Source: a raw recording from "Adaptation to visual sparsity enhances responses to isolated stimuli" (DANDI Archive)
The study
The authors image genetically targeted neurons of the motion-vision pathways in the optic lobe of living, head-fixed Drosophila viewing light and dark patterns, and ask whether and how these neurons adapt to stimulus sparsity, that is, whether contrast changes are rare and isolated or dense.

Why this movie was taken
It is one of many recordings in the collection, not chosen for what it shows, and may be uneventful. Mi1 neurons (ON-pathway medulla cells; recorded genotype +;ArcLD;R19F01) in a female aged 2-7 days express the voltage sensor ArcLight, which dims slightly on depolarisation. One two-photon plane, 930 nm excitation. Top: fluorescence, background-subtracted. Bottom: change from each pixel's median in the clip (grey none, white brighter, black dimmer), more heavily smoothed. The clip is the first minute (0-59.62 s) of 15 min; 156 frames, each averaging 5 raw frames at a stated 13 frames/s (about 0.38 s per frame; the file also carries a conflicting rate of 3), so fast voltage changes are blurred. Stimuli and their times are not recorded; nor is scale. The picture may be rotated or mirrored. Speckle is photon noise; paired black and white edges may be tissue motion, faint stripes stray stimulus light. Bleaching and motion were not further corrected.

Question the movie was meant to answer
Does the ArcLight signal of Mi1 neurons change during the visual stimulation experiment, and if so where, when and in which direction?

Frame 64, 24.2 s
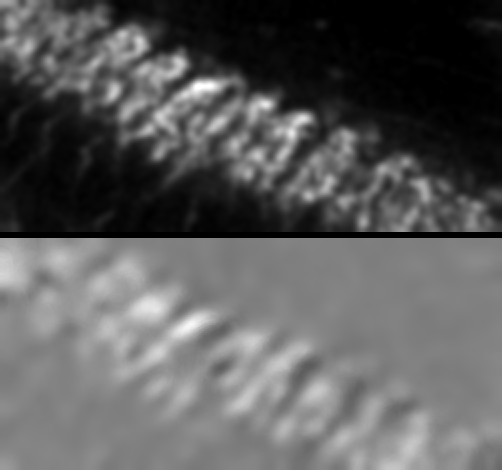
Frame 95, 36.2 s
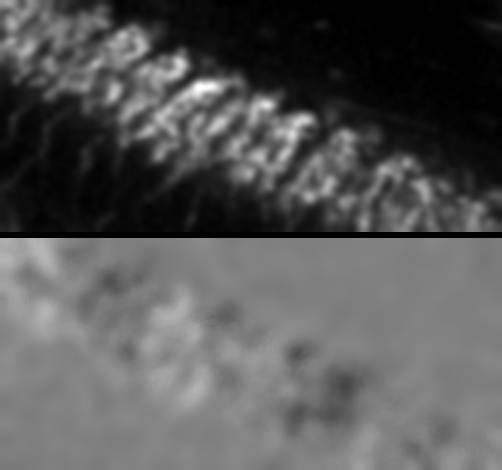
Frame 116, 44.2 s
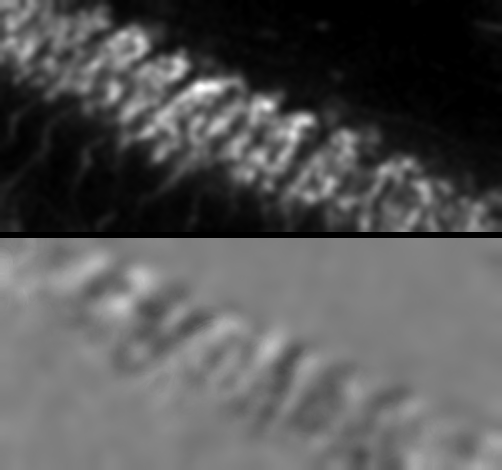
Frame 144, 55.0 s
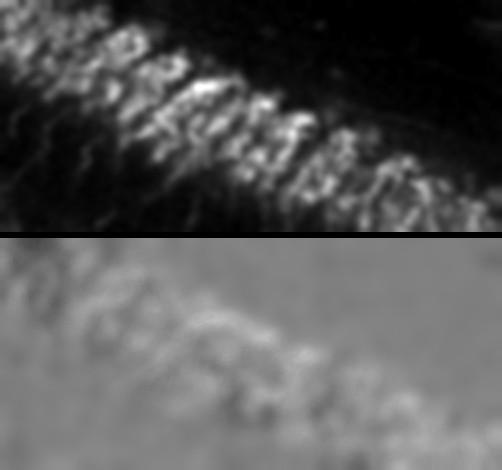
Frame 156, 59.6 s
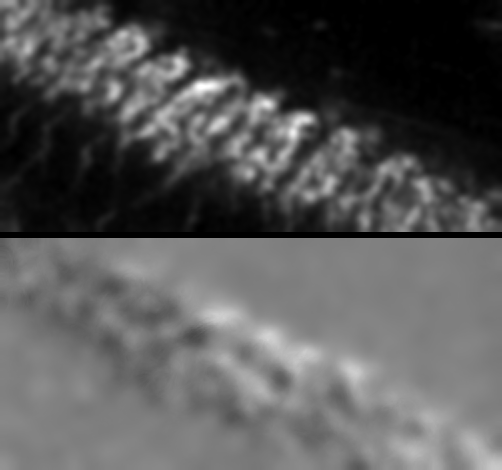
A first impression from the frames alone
An island of Mi1 columns runs ahead of its neighbours on both transitions. At 30.4 s this group is already brighter than its median while columns on both sides are still dim; at 50.8 s it is again brightest, with dimmer columns farther along. At 35.8-36.2 s the same place is dim while the middle columns are still bright, before the band as a whole falls at about 36.5-36.9 s. Leading on both the rise and the fall is a phase lead, not just a smaller or noisier response. Columns flanking it on both sides lag, so a single edge sweeping steadily along the row does not explain it simply. It could reflect local stimulus structure (bars or patches), or Mi1 terminals whose response decays within each half cycle, from local adaptation or surround inhibition (all inference). I know of no reason for neighbouring Mi1 cells to differ this way under a uniform flicker.

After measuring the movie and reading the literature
A few fly vision columns fade sooner
In one fly, a patch about two columns wide in a row of Mi1 visual neurons seems to run ahead of its neighbours mainly because its voltage signal fades within each two-second half of a repeating cycle (both halves in 9 of 12 cycles), while it switches at about the same moment; the cause is untested.

Mi1 neurons repeat once per column of the fly's optic lobe, and under a common flicker neighbours are expected to behave alike (established knowledge). In this ArcLight movie the row alternates bright and dim every 4.06 s. Band means of four of five ArcLight flies correlate at zero lag (r 0.31-0.65; rec_16123789 fits better one frame away), so a common stimulus, unrecorded, probably drives it.

What cannot be tested comes first: without stimulus or receptive fields, the cause stays open. The island also repeats in none of the four other ArcLight flies. One has a different graded pattern (p=0.023, uncorrected), two are not significant, one lacks a clear response.

The observation holds. At 30.4 s the patch is +1.4% against -3.6% and -2.5% beside it; at 36.2 s -0.5% against +3.2% and +2.5%. Its fundamental leads the middle columns by 0.44 s (0.27-0.60) and the far ones by 0.29 s (0.14-0.44).

Is it a true lead, or decay after a shared switch? The patch recovers in the dim half in 11 of 12 cycles and fades in the bright half in 10 of 12 (both in 9); middle columns do both in 2, far columns in 5, the left end in none. This alone is not decisive, since a simulated 0.3 s shift gives similar numbers. Three tests favour decay. The steepest transitions differ by a median of zero, though the interval reaches a 0.39 s lead. A same-onset adapting copy of the neighbours predicts held-out cycles better than a shifted copy (R2 0.65 against 0.54), in 8 of 10 cycles. Simulated shifts were never mistaken for adaptation. A small added lead remains possible. The reader's claim of a phase lead is thus only partly right; the alternative offered, decay within each half cycle, fits better.

The row pattern is reproducible (first against last six cycles r=0.94). Choosing the place on half the cycles worked in three of four splits and failed in one. The effect is weak in the first four cycles, perhaps drift or adaptation.

Could processing have made it? Five-frame averaging blurs but does not create it in simulation, and it survives without detrending or motion regression. Sideways motion is small; axial motion is untestable. The excerpt is one minute of fifteen, so persistence is unknown.

Mi1 flash responses are known to be transient then sustained and shaped by GABAergic feedback (PMC13211874), and timing varies between columns in Tm9 (PMC10882054). What is left as new is a one-fly map for Mi1 voltage. Receptive-field position is my inferred cause. The source abstract does not mention it; the paper could not be read.

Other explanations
1. Pure phase lead. For: fundamental lead 0.3-0.6 s; transition interval allows up to 0.39 s; shift wins 2 of 10 held-out cycles; early-late sizes fit a 0.3 s shift. Against: worse held-out fit, 0 of 160 simulated shifts mistaken for adaptation, median transition difference zero. About 10% as main cause.

2. Local pattern in the stimulus (bar, patch, edge) repeated each half cycle. For: some cycles, around 49.5-51 s, show a diagonal residual; stimuli unknown. Against: only that the waveform recurs, which a repeated local stimulus would also do. Not testable here; part of the geometry explanation.

3. Intrinsic column-to-column differences. For: graded reproducible map in this fly. Against: no receptive fields, no second stimulus, island in 0 of 4 other flies. About 25%.

4. Motion, focus, stray light. Against; uniform stray light cannot give opposite waveforms along the row. Locked axial motion is not testable from one plane. About 8%.

5. Drift or bleaching: cannot give a repeated 4 s waveform. Growth of the effect over cycles (r=0.58, 12 cycles) may be drift settling or adaptation; unresolved.

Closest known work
Nearest: PMC13211874 (opened in passages). Mi1 calcium responses to full-field ON flashes are transient then sustained; silencing the GABAergic feedback cell C2 raises the peak, which then decays slowly. Same: cell type, transient-sustained waveform, inhibition shaping it. Differs: calcium; no column-by-column map in the passages read.

PMC10882054 (opened in passages): Tm9 varies across columns in receptive-field size and temporal response, as an exception among columnar types. Same kind of heterogeneity; differs in cell type and pathway.

PMC8371135 (opened in passages): Tm9 receptive-field variability passes to T5. Spatial, not Mi1.

PMC11450186 (opened in passages): luminance gain control in Tm neurons; no Mi1 column differences in the passages read.

PMC7003801 (tried): not in the open collection, unread.

Left as new: only a smooth map, in one fly, of how transient the Mi1 voltage response is along neighbouring columns.

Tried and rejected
Equal phase everywhere: rejected. Pure shift as the main account: disfavoured. Early-late decay as proof by itself: rejected, a shift mimics it. Edge-motion artefact: disfavoured. Fluke of chosen place: 3 of 4 split selections hold, 1 fails. Sharply bounded island: softened, phase rises gradually toward it and falls beyond. Same island in other flies: not found. Averaging: simulated 5-frame averaging and detrending gave at most 0.24% recovery and 0.15% decay from an unshifted square wave.

